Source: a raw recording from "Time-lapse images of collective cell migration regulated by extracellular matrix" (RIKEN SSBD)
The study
The authors seed human bronchial epithelial (NHBE) or MDCK cells sparsely or as stencil-shaped patches and film them to test how extracellular matrix affects collective migration. Across the collection, conditions include a printed fibronectin zone or none, a Matrigel cover or none, and Matrigel locally carved with magnetic beads before imaging.

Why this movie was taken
It is the Matrigel-covered condition for a circular patch. Primary normal NHBE cells were seeded on a dish through a PDMS stencil; the stencil was removed after 4 h and the cells were covered with growth factor-reduced Matrigel, a basement-membrane gel, before imaging. Greyscale phase contrast, no fluorescent marker, one panel, 4x objective, 3.77 µm per pixel (field 3623 x 2718 µm). There are 433 frames, 10 min apart, from 0 to 72 h; every second frame of a 5 min recording is shown, at one fixed contrast (gamma 0.8). Time 0 is the start of recording; its delay after seeding is unknown. No stimulus during recording is documented. The record does not identify the objects outside the patch. At this scale, fine cell detail is limited and the gel itself is not labelled.

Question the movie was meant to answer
How, if at all, do the outline, area and cell movements of a circular NHBE patch change over three days under a Matrigel cover?

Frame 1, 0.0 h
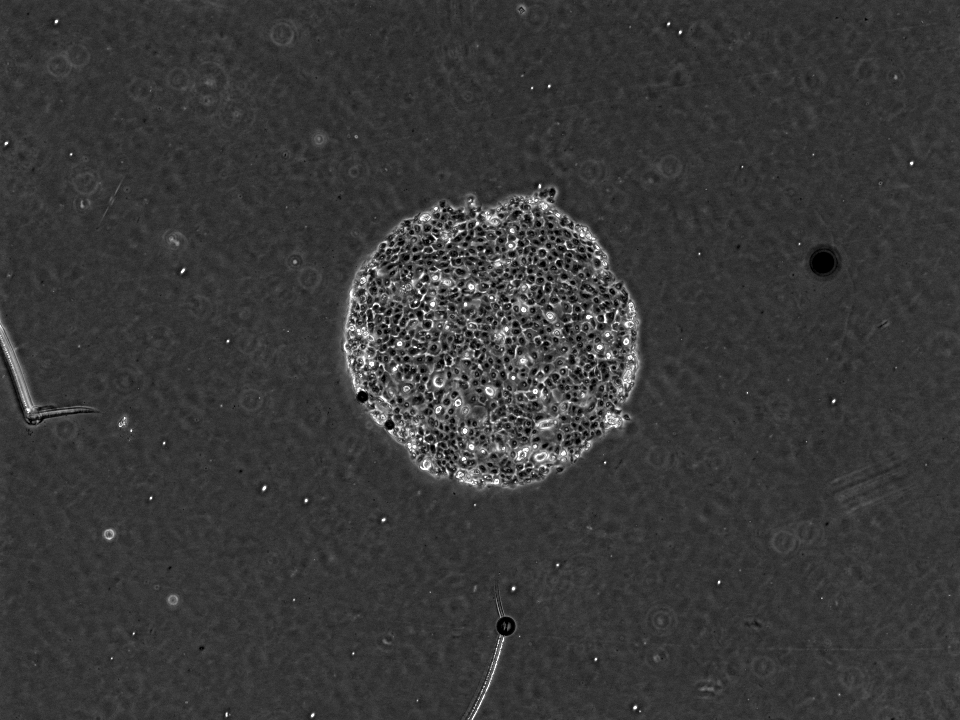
Bronchial basal-type epithelial cells, the progenitors that line the airway and reseal it after injury, form this island. In other epithelia, cadherin junctions hold such cells in a sheet and integrins anchor them to matrix below. When a barrier is lifted, edge cells normally extend lamellipodia, pull on the substrate and draw followers after them, while proliferation and crowding inside add to the push. Here a basement-membrane gel rich in laminin and collagen IV covers the cells. It could offer adhesion ligands and promote spreading, give the cells a second surface to engage, or act as a physical barrier; the movie tests which outcome prevails over three days.

At the start the sheet is confluent and about 1.1 mm across, with small, closely packed polygonal cells, and it still keeps the stencil's circular outline. The margin is mostly smooth, with only a few cells or clumps jutting out and no broad lamellipodia resolvable at this scale, so collective outward migration has not visibly begun. Phase-bright rounded cells are scattered through the sheet and thickened material lines parts of the rim; these are probably dividing, dying or loosely attached cells, and piled-up cells left by the stencil wall. One frame cannot show whether cells are already moving within the island.

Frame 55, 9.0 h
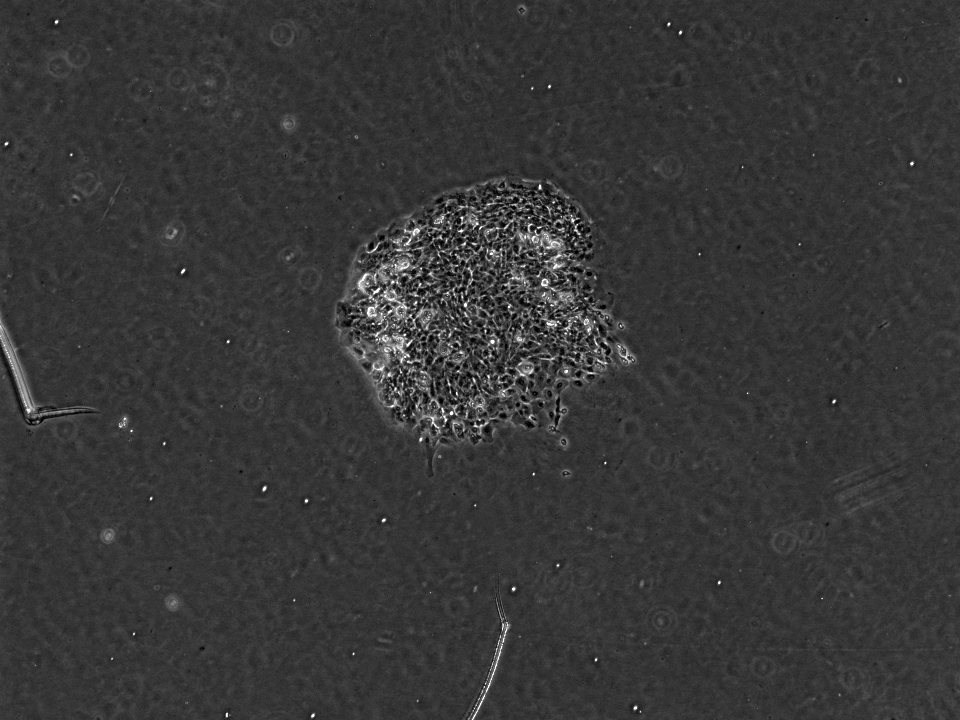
The sheet first flattened and spread slightly, then lost its circular symmetry as its cells moved together toward the upper margin. Area rose by nearly a tenth to a maximum at about 2–3 h, while edge cells extended a thin lamellar fringe, widest at the left. Interior cells were already drifting upward at about 14 µm/h in the first hour, later about 20 µm/h, so directed movement preceded the change in outline. The lower margin yields from about 3–4.5 h and the right margin from about 4.5–6 h. By 9 h the lower edge has retreated by roughly 150 µm and the upper edge has advanced by less than half of that, leaving about four-fifths of the starting area. Thin strands and a few isolated cells mark the ground given up, as expected if the rear is pulled off its adhesions.

Lower cells move up faster than those near the upper edge, so the interior packs more tightly and its cells become elongated and locally aligned, which suggests that junctions transmit tension. The shared one-way movement favours early collective polarity; contraction alone should draw all margins toward the middle, though it probably helps detach the rear. Matrigel ligands may be what activates the cells, but this movie alone cannot show that. So far the gel has not blocked movement, nor produced uniform expansion.

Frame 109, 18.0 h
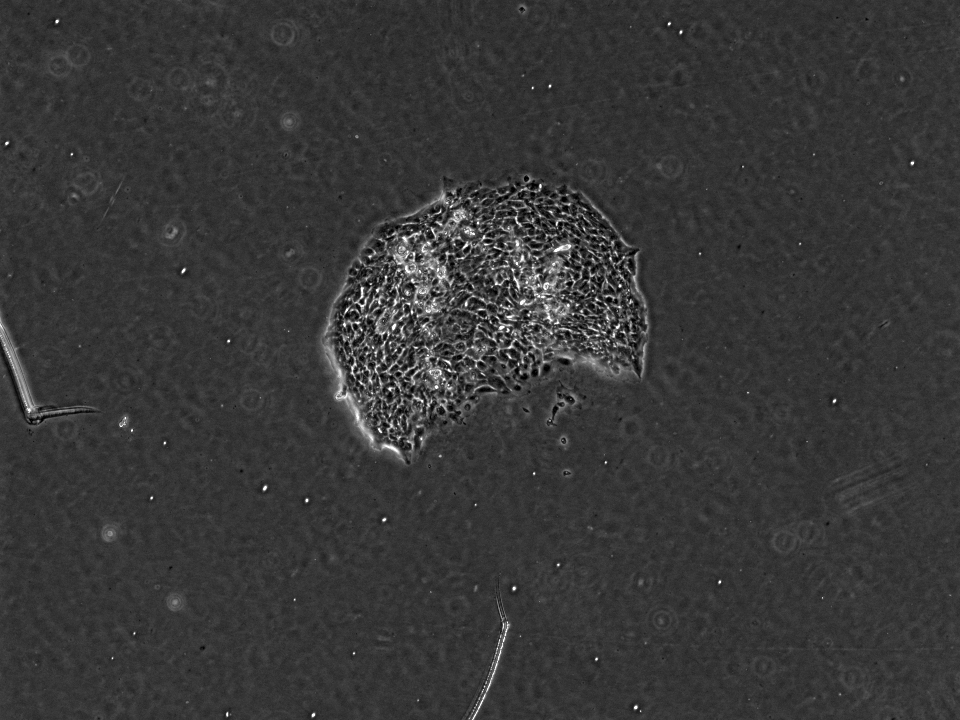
The sheet's cells reverse direction at about 13.5 h, before most of its outline does. Until then they still drift upward, and those near the upper margin curve clockwise toward the right flank. They then stream downward, fastest along both flanks, reaching about 33 µm/h by 18 h. The lower middle withdraws until about 15–16 h and then holds, so the island has become a crescent. The right margin that had given way re-advances by roughly 120–150 µm, mostly after 12 h, and the lower-left flank grows into a pointed lobe from 15 h. The upper edge gains little, stalls after about 13.5 h and has begun to slip back by 18 h. Area recovers by about a tenth, so contraction no longer dominates.

The advancing rim becomes smooth and phase-bright, with cusps joined by shallow arcs. In other epithelia, such arcs often mark contractile actin cables strung between adhesive points; that is probable here. The former trailing side stays ragged, leaving its stranded cells in place. Elongated cells curve along the flanks, then look more polygonal by 18 h, while piled clusters end up deeper inside. A thin fringe at the lower right at 18 h is probably renewed protrusion, because the cells behind it are now moving that way.

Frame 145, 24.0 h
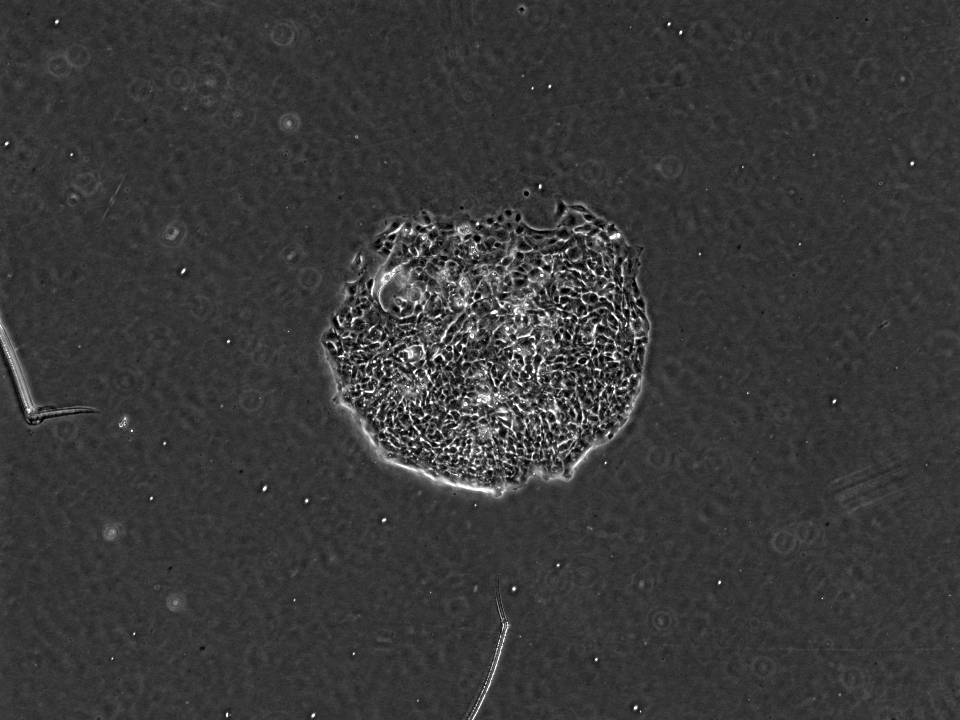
The downward stream that began last interval now carries the whole sheet, and its edges follow: the lower margin advances while the upper edge, which led earlier, gives way. Interior cells move almost in parallel at about 33 µm/h, including those along the flanks, whose outline barely changes because cells slide along it. The two lower lobes converge and the notch between them fills by roughly 380 µm in 6 h, faster after about 21 h, absorbing the stranded cells and restoring a nearly round outline. The stream itself covers only about 200 µm in that time, so edge cells also spread ahead of it, and area rises by about a fifth. The thin lower-right fringe at 18 h was therefore renewed protrusion.

Meanwhile the upper margin withdraws by about 100 µm and becomes ragged, leaving concave gaps and protruding cells. Cells pack tightly behind the smooth lower rim but look looser near the top, as expected when a sheet is carried away from its rear. Proliferation alone would not explain such aligned transport; coordinated crawling with junctional pulling is more likely. The polarity is evidently not fixed, and may swing through mechanical feedback between edge and interior.

In the upper left, a phase-bright cluster opens after 21 h into an arc-bounded patch, possibly a tear under tension or a fluid-filled blister.

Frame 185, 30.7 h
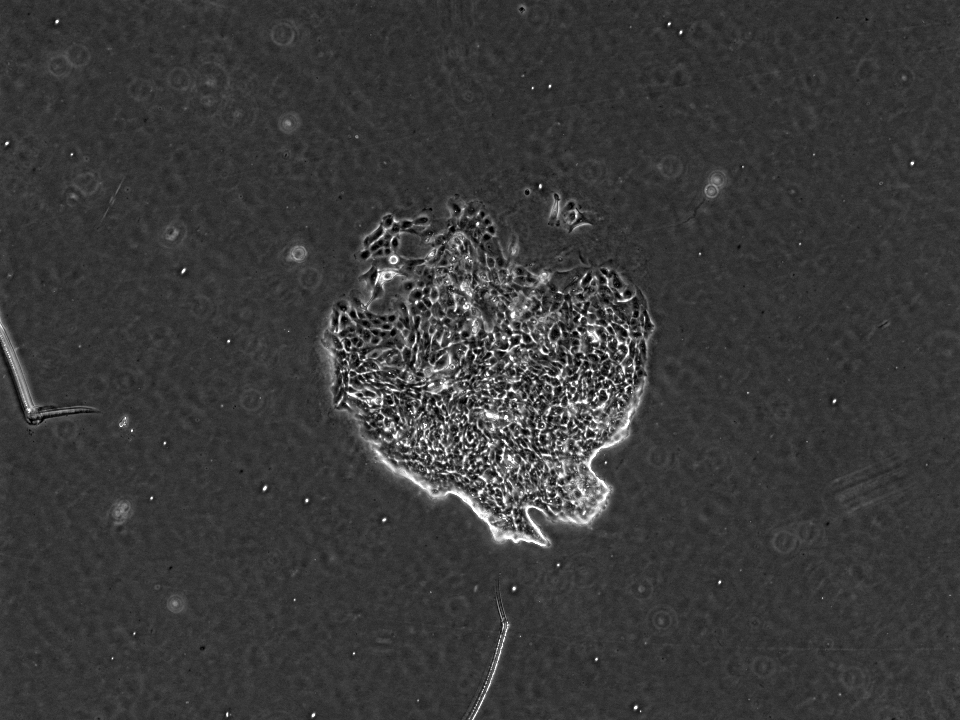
The sheet's downward stream is dying out even as its lower front splits into lobes and its rear is pulled apart. Interior flow falls from about 29 µm/h at 24 h to about 8 µm/h by 30 h, and cells along the left flank are almost at rest by then, while those on the right still move down. Two pointed cusps at the lower rim by 25.2 h become tightly packed multicellular lobes with a cleft between them, and the front gains about 160–200 µm. Tissue in the lobes keeps moving outward as the sheet behind slows, which resembles leader-driven fingering in other epithelia; uneven resistance from the gel could also let only parts of the rim through.

At the rear, the upper-right margin withdraws by roughly 240 µm. A horn of cells left there thins into a strand by 28.5–29.5 h and has broken by 30.7 h, stranding a few cells, as expected when adhesion to the matrix outlasts cell–cell junctions under tension. The upper-left patch opens to the outside and is bridged by stretched cells, which favours a tear over a blister. The flanks' outline barely moves and area rises only slightly, so the sheet has mainly been translocating, but that translocation is now ending.

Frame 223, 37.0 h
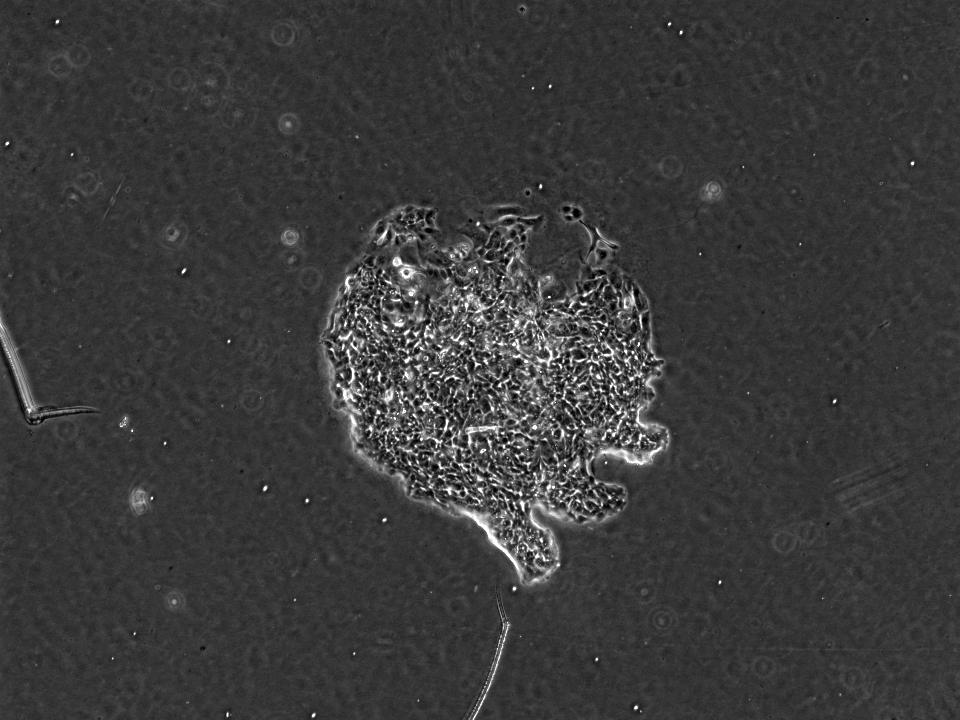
The sheet's interior reverses again at about 32.5 h while its lower fingers are still growing, so bulk and edge now move in opposite directions. Cells on the left flank turn upward first, and by 37 h the interior as a whole drifts up at about 20 µm/h. The lowest lobe nevertheless elongates by about 150 µm, its tissue still moving outward until roughly 35.5 h, when its tip stops. Its neighbour extends sideways, and a third lobe emerges from the lower-right flank by 33.8 h and projects roughly 140 µm by the end. The clefts between them scarcely move, so the edge there is probably pinned by contractile actin arcs, poor adhesion or resistant gel. Along the lower-left side the smooth bright rim breaks into small scallops and creeps outward.

Rear retreat has largely stopped, as expected once the interior flow no longer pulls away from it. The upper-left tear mostly fills as cells from both sides close in, and the thin, spread region beside it becomes densely packed. Stranded cells near the upper right move back and reach the shoulder by 37 h, so detachment was not permanent. With the rear held and the lobes still out, area grows by about a seventh; proliferation may contribute, but divisions are not resolvable.

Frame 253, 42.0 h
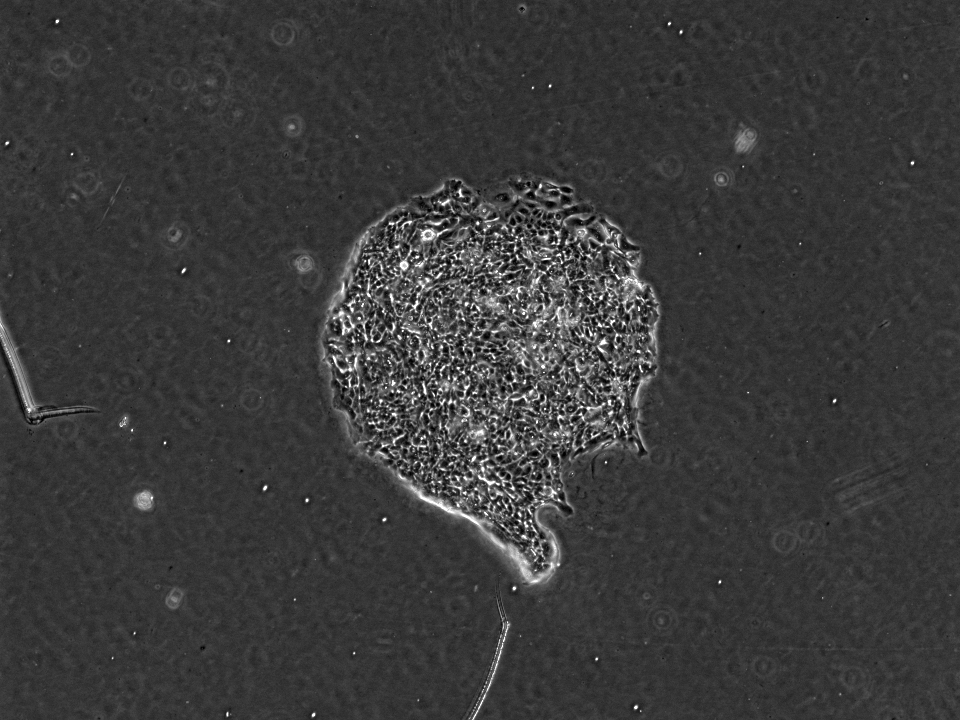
The sheet's edges now follow the upward turn its interior had already made: the former upper rear becomes the front, and the fingers below are drawn back. Interior flow strengthens from about 20 to 31 µm/h and becomes closely aligned. The deep bay at the upper right, about 400 µm, narrows as cells converge from both sides and is largely closed by about 41 h, taking in the stranded cells. The upper margin then lies about 100 µm further out, with large, loosely packed cells along it, as expected of spreading leaders.

Below, the middle lobe shortens by about 200 µm from 37.8 h and the lower-right lobe collapses. Both end as pointed spikes, probably trailing cells still held by adhesions. The lowest lobe narrows while its tip stays put, and its left rim straightens into a bright, taut-looking edge, consistent with tension.

The leader-like fingers were therefore reversible, not committed outgrowths. As in the earlier downward turn, the interior changed direction several hours before the margins, so polarity is probably set across the connected sheet rather than by its leaders alone. What triggers the switch is not visible.

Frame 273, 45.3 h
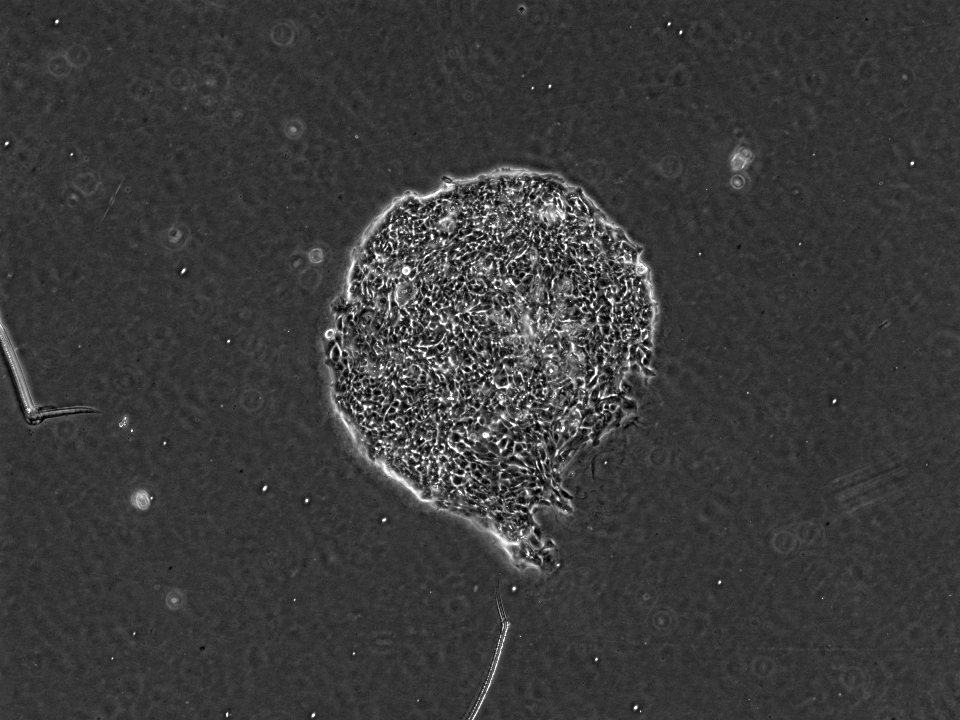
The upward polarity is consolidating: the sheet's upper edge is maturing into a cohesive front, while the lower lobes become its trailing side. Cells fill the shallow notch in the upper margin by about 43.2 h and carry that edge roughly 50 µm outward, with little further gain. The large, loose cells there then give way to small, packed ones behind a smooth, phase-bright rim. I called them spreading leaders, but they may instead have been stretched remnants of the old rear, compacting as followers arrived.

Below, the lower-right spike lets go, mostly by 43.7 h, leaving a ragged, slanting margin. The lowest lobe loses its smooth cap from about 43.2 h and withdraws about 50 µm, ending in loose cells; its left rim stays bright. Cells elongated along its base suggest tension toward the remaining anchor points.

Smooth rims thus change ends with polarity, which fits local switching between contractile or protrusive edge organisation and adhesive trailing, though no marker shows actin.

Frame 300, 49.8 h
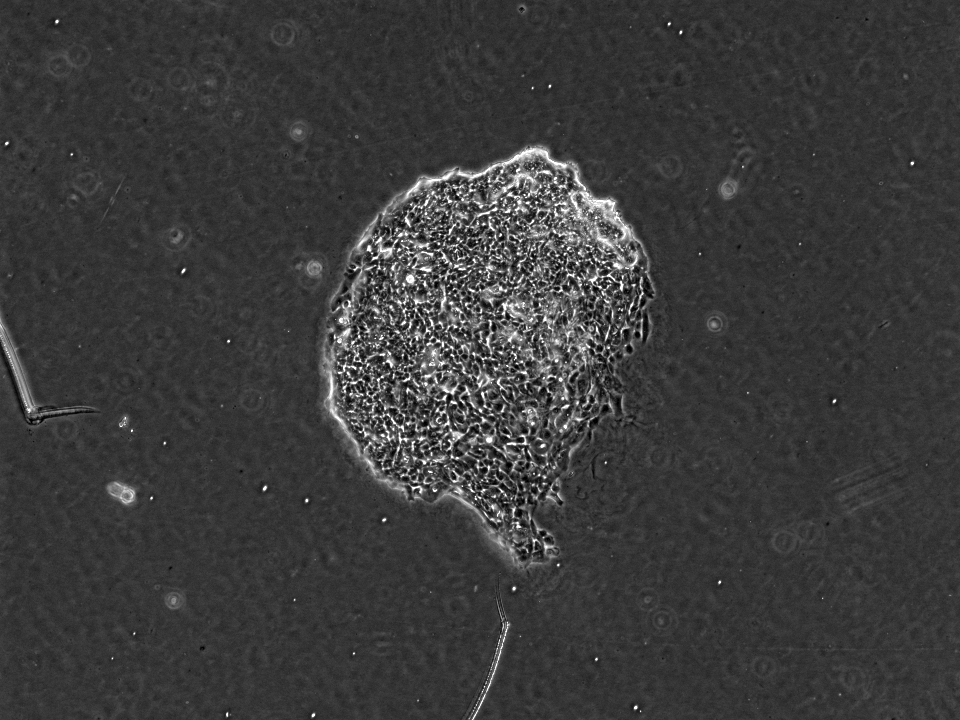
The sheet still flows upward, but more slowly and less uniformly, and its front is no longer an even arc: the apex surges while the shoulder beside it bunches up. Mean upward flow falls from about 28 to 19 µm/h. Left-flank cells still climb at about 30 µm/h, those on the right flank slow to about 10 µm/h, and those near the top bend to the right, giving the sheet a growing clockwise turn. Little happens at the upper edge until about 47.7 h. The apex then gains roughly 70 µm and becomes pointed. From 48.3 h the upper-right shoulder, where these streams converge, thickens into a broad phase-bright band, with a shallow notch separating it from the apex. Cells are probably crowding or piling there behind an edge that contracts or meets resistant gel, though height cannot be read. The mature, cohesive front I described was therefore only temporary.

The rear keeps yielding. The lower-right margin withdraws by up to about 100 µm, leaving elongated cells and spikes, and the lower-left rim bends inward, narrowing the neck of the lowest lobe. Its tip scarcely moves, so it is probably still anchored while the sheet pulls away. Cells near its base look larger and looser, consistent with stretching. The left outline stays put because cells slide along it.

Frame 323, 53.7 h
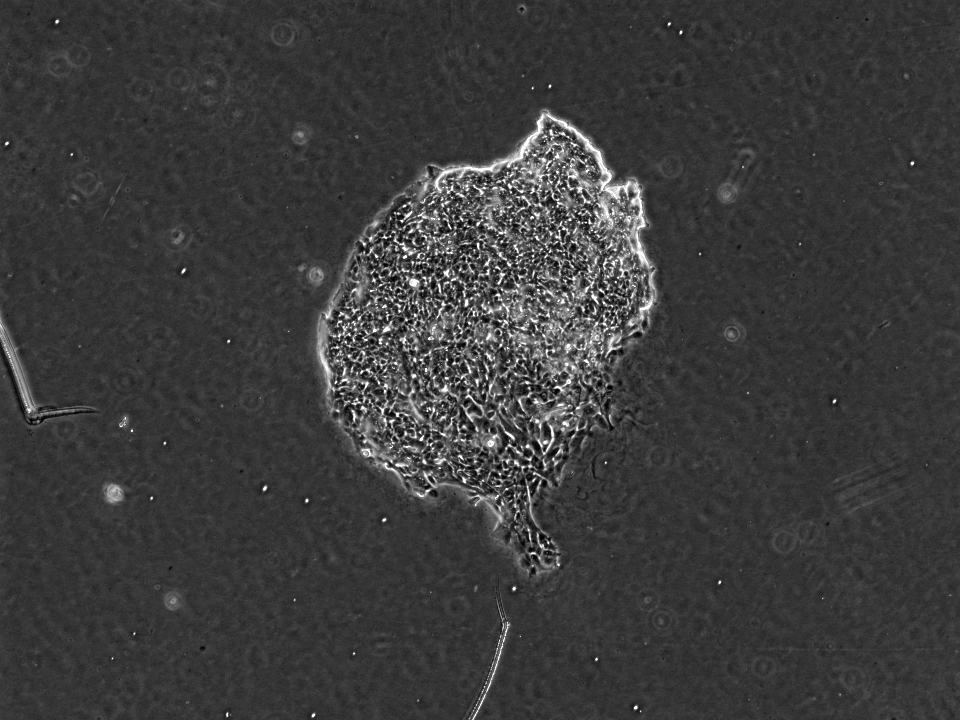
The sheet begins to rotate as a whole: from about 51 h right-flank cells reverse and stream downward at about 30 µm/h, while left-flank cells still climb at a similar speed and those near the top run to the right. The sheet turns clockwise at about 2.5° per hour. Freely spreading kidney epithelial sheets can form a similar tissue-wide vortex, explained by a model in which flow and cell polarity reinforce each other (PMC7498264), and unconfined T84 colonies also rotate (PMC9943890).

As this stream meets the upper margin, a second round of fingering develops there. The apex advances steadily by about 130 µm and sharpens into a multicellular lobe. The thickened shoulder breaks out from about 51 h as a second lobe, roughly 100 µm further out, across a persisting cleft, so its crowding was a prelude to advance. Left of the apex, a bright concave arc forms to a cusp and barely moves, as a pinned contractile edge would. On the right flank, loose edge cells are gathered behind a smooth bright rim by 53 h as the stream arrives.

Below, the neck narrows from both sides and a side spike retracts by about 52 h, but the tip stays put or creeps outward slightly. Long cells fan into the neck, supporting tension against an anchored tip, though tip cells may also be crawling away.

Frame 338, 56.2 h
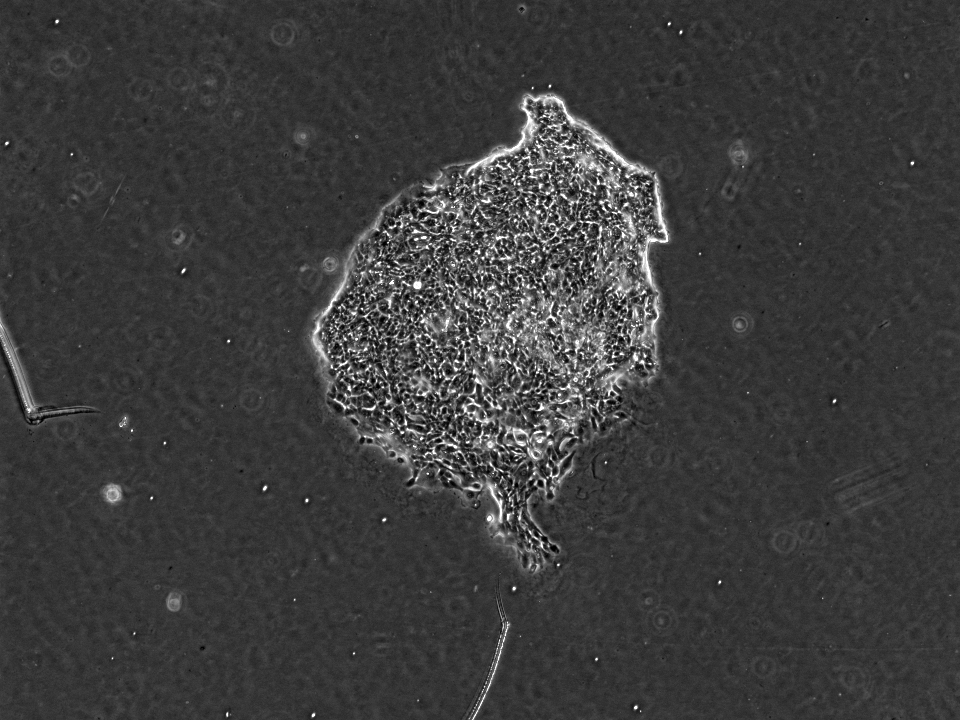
The sheet's clockwise stream now feeds its right side: the upper fingers merge into a broader front and the advance shifts toward the right flank. Right-flank cells move down at about 50 µm/h and left-flank cells up at about 33 µm/h. The cleft beside the apex begins filling by 54.5 h and is a nearly straight rim by 56.2 h, so it was not a lasting pinning point. The apex gains only about 60 µm and changes from pointed to blunt, while a cusp on the right shoulder extends roughly 80 µm. The lower right flank also recovers lost ground behind a bright rim; cells arriving from above probably supply it, though its edge cells may be repolarising too.

The opposite margins yield. The upper-left cusp I described as pinned lets go around 54.5–55 h, and the edge beside it withdraws by about 60 µm and becomes ragged, although the arc itself holds. The lower-left rim loses its smooth border and loosens, while the left flank sharpens into a small point.

Below, the tail thins and its rounded end frays into strands with little retreat, consistent with a still-anchored tip. Long cells at its base become more compact, perhaps because tension there has partly relaxed.

